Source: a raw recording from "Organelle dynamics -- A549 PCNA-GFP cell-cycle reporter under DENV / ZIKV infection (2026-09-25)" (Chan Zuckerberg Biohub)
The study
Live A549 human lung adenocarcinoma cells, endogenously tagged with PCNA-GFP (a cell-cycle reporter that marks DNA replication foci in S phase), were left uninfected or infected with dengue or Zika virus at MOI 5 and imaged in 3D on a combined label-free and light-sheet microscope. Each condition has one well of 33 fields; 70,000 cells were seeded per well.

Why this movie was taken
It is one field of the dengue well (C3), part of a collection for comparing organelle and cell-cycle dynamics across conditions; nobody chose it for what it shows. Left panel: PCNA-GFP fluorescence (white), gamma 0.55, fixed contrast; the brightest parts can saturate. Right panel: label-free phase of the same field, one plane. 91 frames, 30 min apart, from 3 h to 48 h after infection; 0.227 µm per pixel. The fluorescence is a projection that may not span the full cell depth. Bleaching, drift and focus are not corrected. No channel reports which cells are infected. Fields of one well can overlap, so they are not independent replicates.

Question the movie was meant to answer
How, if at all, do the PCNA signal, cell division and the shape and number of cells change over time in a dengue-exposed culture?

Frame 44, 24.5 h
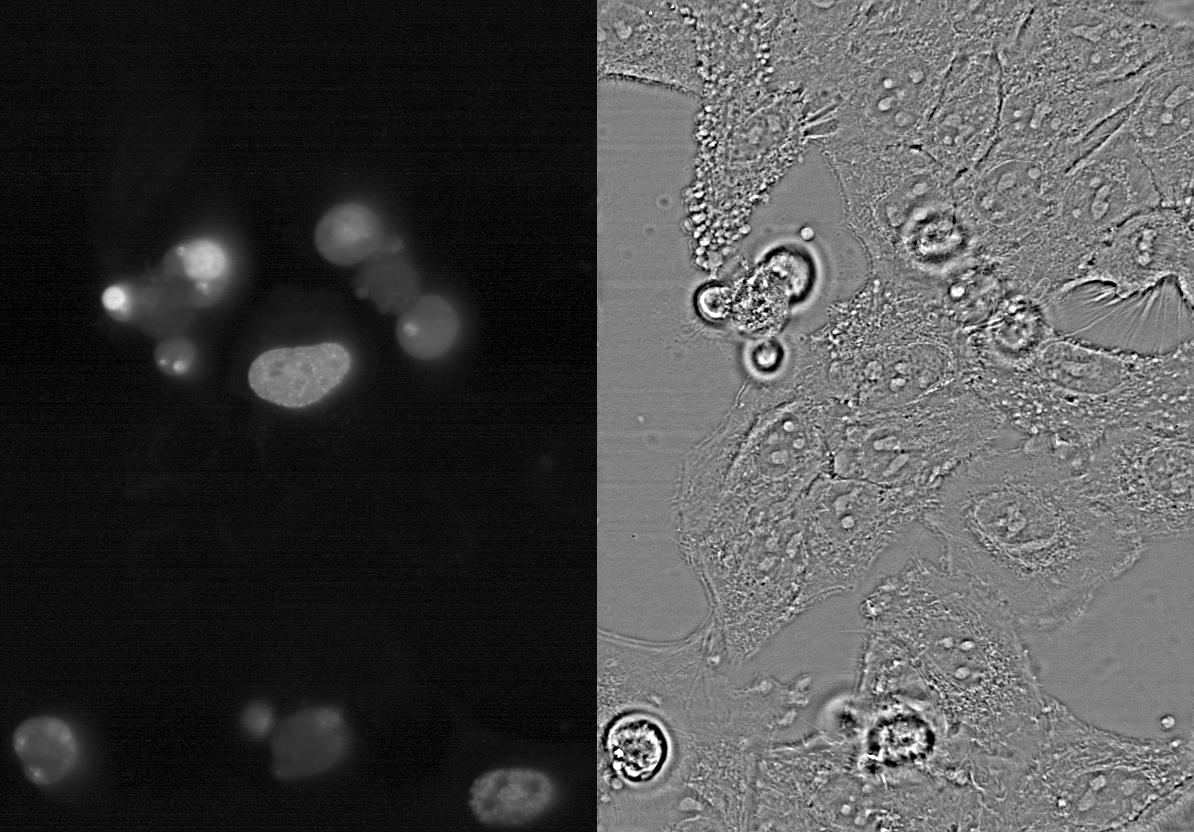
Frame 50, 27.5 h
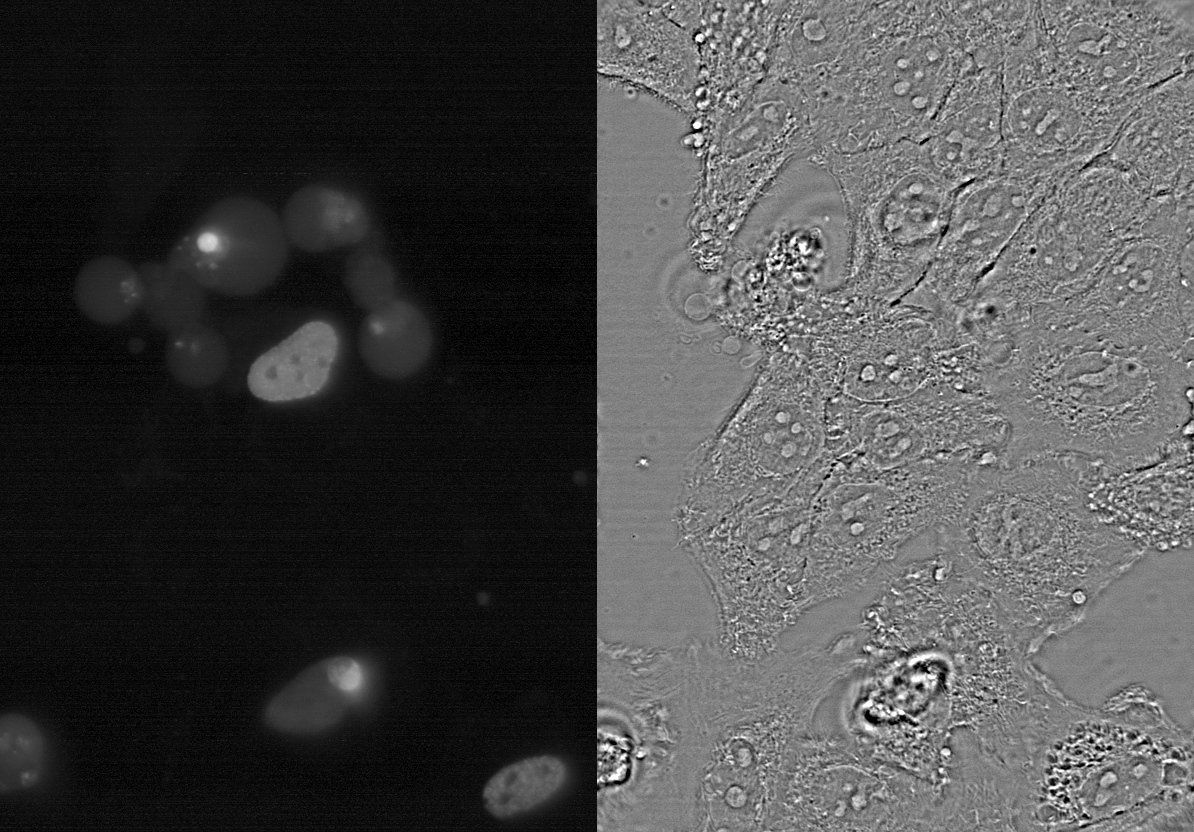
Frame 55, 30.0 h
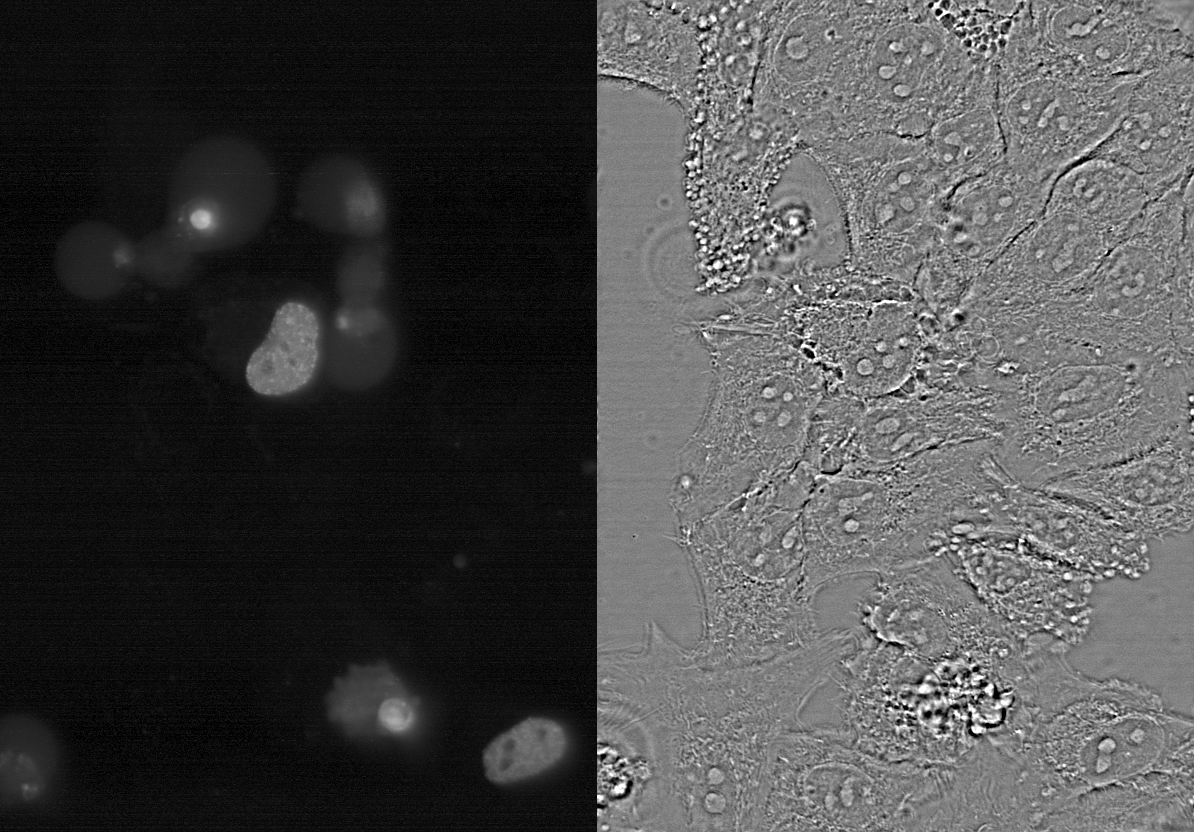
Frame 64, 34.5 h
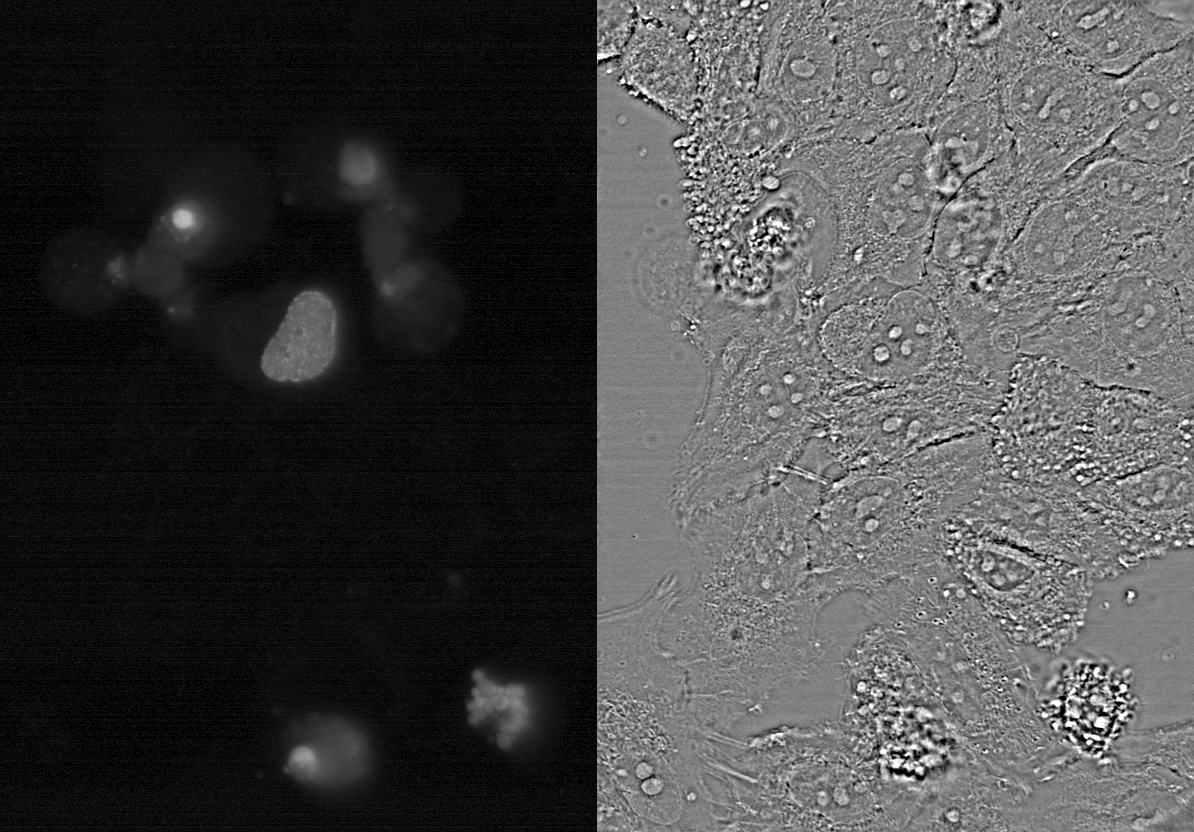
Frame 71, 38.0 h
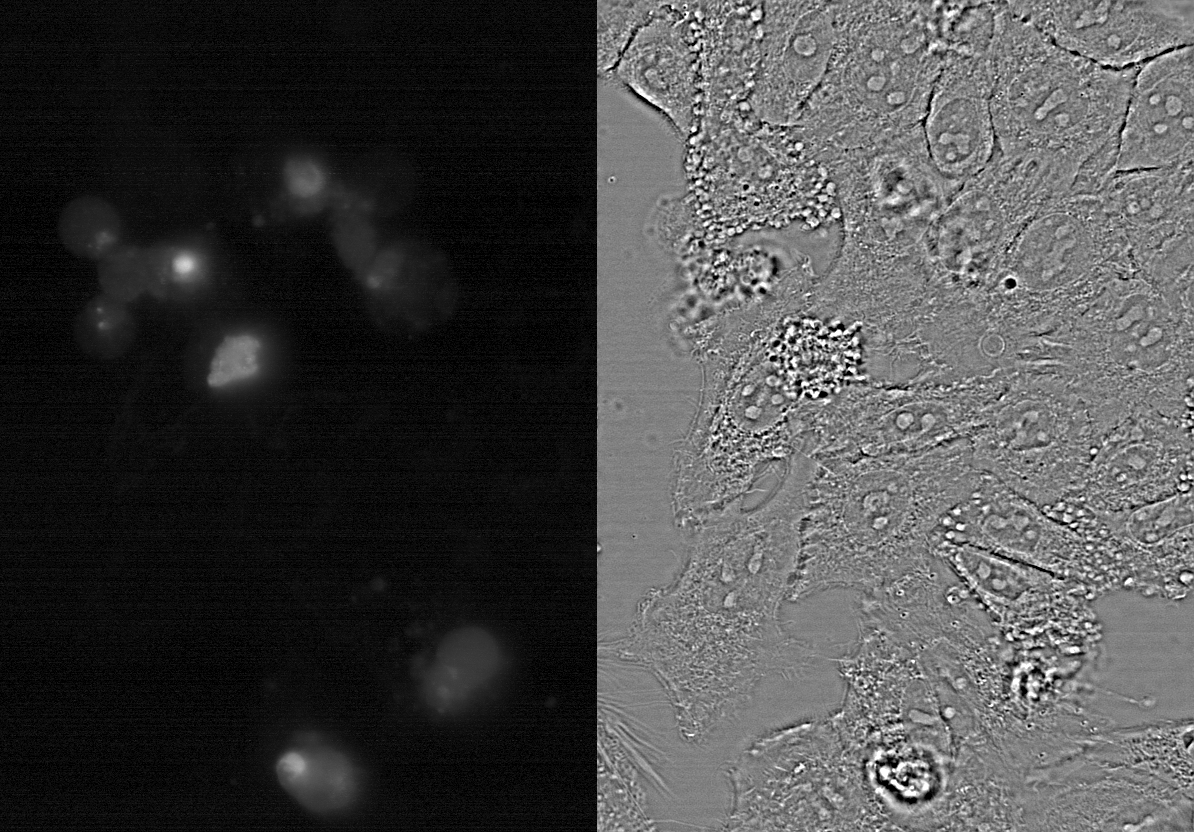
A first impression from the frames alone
A cell that had almost cleared its replication foci reloads PCNA for about 7 h, clears it again, then dies without mitosis. Seen: foci thin out by 26.5-27.5 h to nearly smooth PCNA around sharp nucleoli. Numerous fine foci return from about 28 h, are dense at 31 h and are gone by 35 h. Smooth PCNA persists to 37.5 h, then the nucleus collapses at 38 h. No nuclear-envelope breakdown lies between the two loading episodes. Known: PCNA loads for replication and for repair synthesis. Inference: re-replication or a short endocycle, restart of a stalled S phase, or extensive repair. The return of a fine, many-foci pattern is not what a simple late-S remainder would give.

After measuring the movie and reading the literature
DNA copying pauses, then restarts without cell division
In a dengue-exposed culture, five nuclei that were copying their DNA lost most of a replication marker for 1.5 to 9 hours and then loaded it again without dividing; in two of the five the marker came back at the same spots, which suggests a pause in one round of copying, but the role of the virus is untested.

Two limits come first. No stain shows which cells are infected, and no DNA-content or EdU measurement exists, so neither the cause nor actual DNA synthesis is tested. The same-site test did not support the focal cell.

PCNA gathers into foci where DNA is copied. The reader described a nucleus that almost lost its foci, regained them, lost them and died without dividing. The pixels agree. Foci strength fell from 0.14 at 17.5 h to 0.054 at 19 h, drifted to 0.042 at 27.5 h, rose to 0.098 at 29 h, dipped, reached 0.100 at 31.5 h and fell to 0.035 at 35 h. At 27.5 h it was near, not at, its G1 level. The nucleus collapsed at 38 h. Nucleus and nucleoli stayed visible in the phase frames sampled, so no mitosis intervened. A projection could hide foci, but sharp nucleoli and an 8 h taper make this unlikely.

The same sequence occurs in four more nuclei, two in each of the two other dengue fields opened, with gaps of 1.5-2.5 h. Two of these then passed through coarse late-S foci and ended S normally. In 2 of the 5 nuclei the foci returned to the same sites: 0.67 and about 0.5 across 3 h, against 0.28 in controls and 0.30-0.37 for unrelated nuclei. In the other three, the focal one included, the correlation was at or near the null.

I infer that the focal cell is a longer, failing pause of one S phase. Its nucleus did not grow in the second episode and its first lacked coarse late foci. Against this, the second also lacked them, and its loading time (12-13.5 h at thresholds close to the control one, 14-15.5 h in controls) does not decide. Re-replication and repair before death remain open.

A dengue link is suggestive only. Controls showed 0 gaps in 12 tracks, the dengue well 5 nuclei in 26 tracks (p about 0.13); by hours the chance of zero is 0.03-0.09, depending on whether corpses are dropped. One well per condition was filmed, and the Zika field had too little S phase.

The record has no paper. The nearest work opened, PMC7366693, shows reversible fork slowing by the integrated stress response under drugs; PMC10653888 shows that response in dengue-4-infected A549. What remains as new is drug-free stop-and-restart in single nuclei. Needed next: this detector over all 33 fields per well, EdU with DNA content, and virus and phospho-eIF2alpha stains.

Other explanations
- Re-replication or short endocycle in the focal cell: 15%. For: many fine foci, no mitosis, about 9 h of weak loading first. Against: no growth; pattern at 31-32 h, with nucleoli masked, looks like its own 15-18 h pattern (judged by eye, not measured). Not excluded without DNA content.
- Repair synthesis before death: 18%. For: PCNA loads at repair; death follows clearing by 3 h. Against only by analogy with the nuclei that resumed normal late S. Not excluded.
- Focus or projection loss: 5%. It could remove foci in principle, since the projection may not span the cell. Against: sharp nucleoli, an 8 h taper, and gaps at different times in different nuclei.
- Wrong nucleus after the stage shift: 2%. Both sides of the 27.5 h gap lie after the shift, so the reader's event does not depend on it.
- Well-wide disturbance or a non-viral difference of well C3: the first is unlikely because gap times differ; the second cannot be excluded with one well per condition.
- Ordinary in all A549 PCNA cells: not excluded. 0 gaps in 12 control tracks against 5 nuclei in 26 dengue tracks: Fisher p about 0.13. The dengue hours (225) include corpses that score as foci; dropping those by eye leaves roughly 150-160, giving 3.4-3.6 expected in 107 control hours (chance of zero about 0.03); without dropping, 2.4 (0.09). Post hoc, clustered, one well.

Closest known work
Nearest opened: PMC7366693 (passages). Integrated stress response slows forks within 1 h, reversibly, in drug-treated U2OS. Same: stress reversibly stops DNA synthesis. Left as new: spontaneous stop-restart seen in single nuclei, no drug, in a virus-exposed culture.
PMC10653888 (passages opened): dengue-4 and Zika cause PKR-dependent eIF2alpha phosphorylation in A549 after 12 h, peaking at 24 h; translation arrest with dengue-4 only. The dengue serotype here is not stated. No host DNA replication in the passages read.
Abstracts only: PMC5225315 (dengue and Zika repress host translation); PMC9937006 (coronavirus, ATR/Chk1 and S arrest); PMC9093132 and PMC5682681 (Zika and DNA damage in neural progenitors); PMC5487892 (checkpoint preserves stalled forks). None reports this in its abstract.

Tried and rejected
- Tracking failed at the stage shift; fixed in a check.
- The automatic detector missed the focal cell (split track); it also flagged a corpse (C3_0384 track 7, second event) and a one-frame dip (track 4), both discarded. Zika tracks 6 and 8 were dying cells.
- Partial cases not counted: the lower-left main cell (0.103, 0.057, 0.084) and C3_0384 track 8 (0.092 to 0.056 to 0.115; correlation 0.45 over 2 h but 0.30 over 3 h).
- Same-site test at or near null in 3 of 5. Frames inside the pause of C3_0211 nucleus 0 correlate 0.31-0.37 with pre-gap foci, also null: no visible memory while off.
- Foci turnover in the focal second episode looked slow (0.47 at 2 h, controls 0.28, null to 0.37): suggestive only.
- My first version quoted 17.5 h of loading as matching one S phase (unequal thresholds), said the second episode was below saturation (not measured), omitted nucleus 5 from the same-site count and left corpses in the dengue hours. All corrected here.
- Not opened: C3_0336, C3_0155, C2_0138 (limit of five).

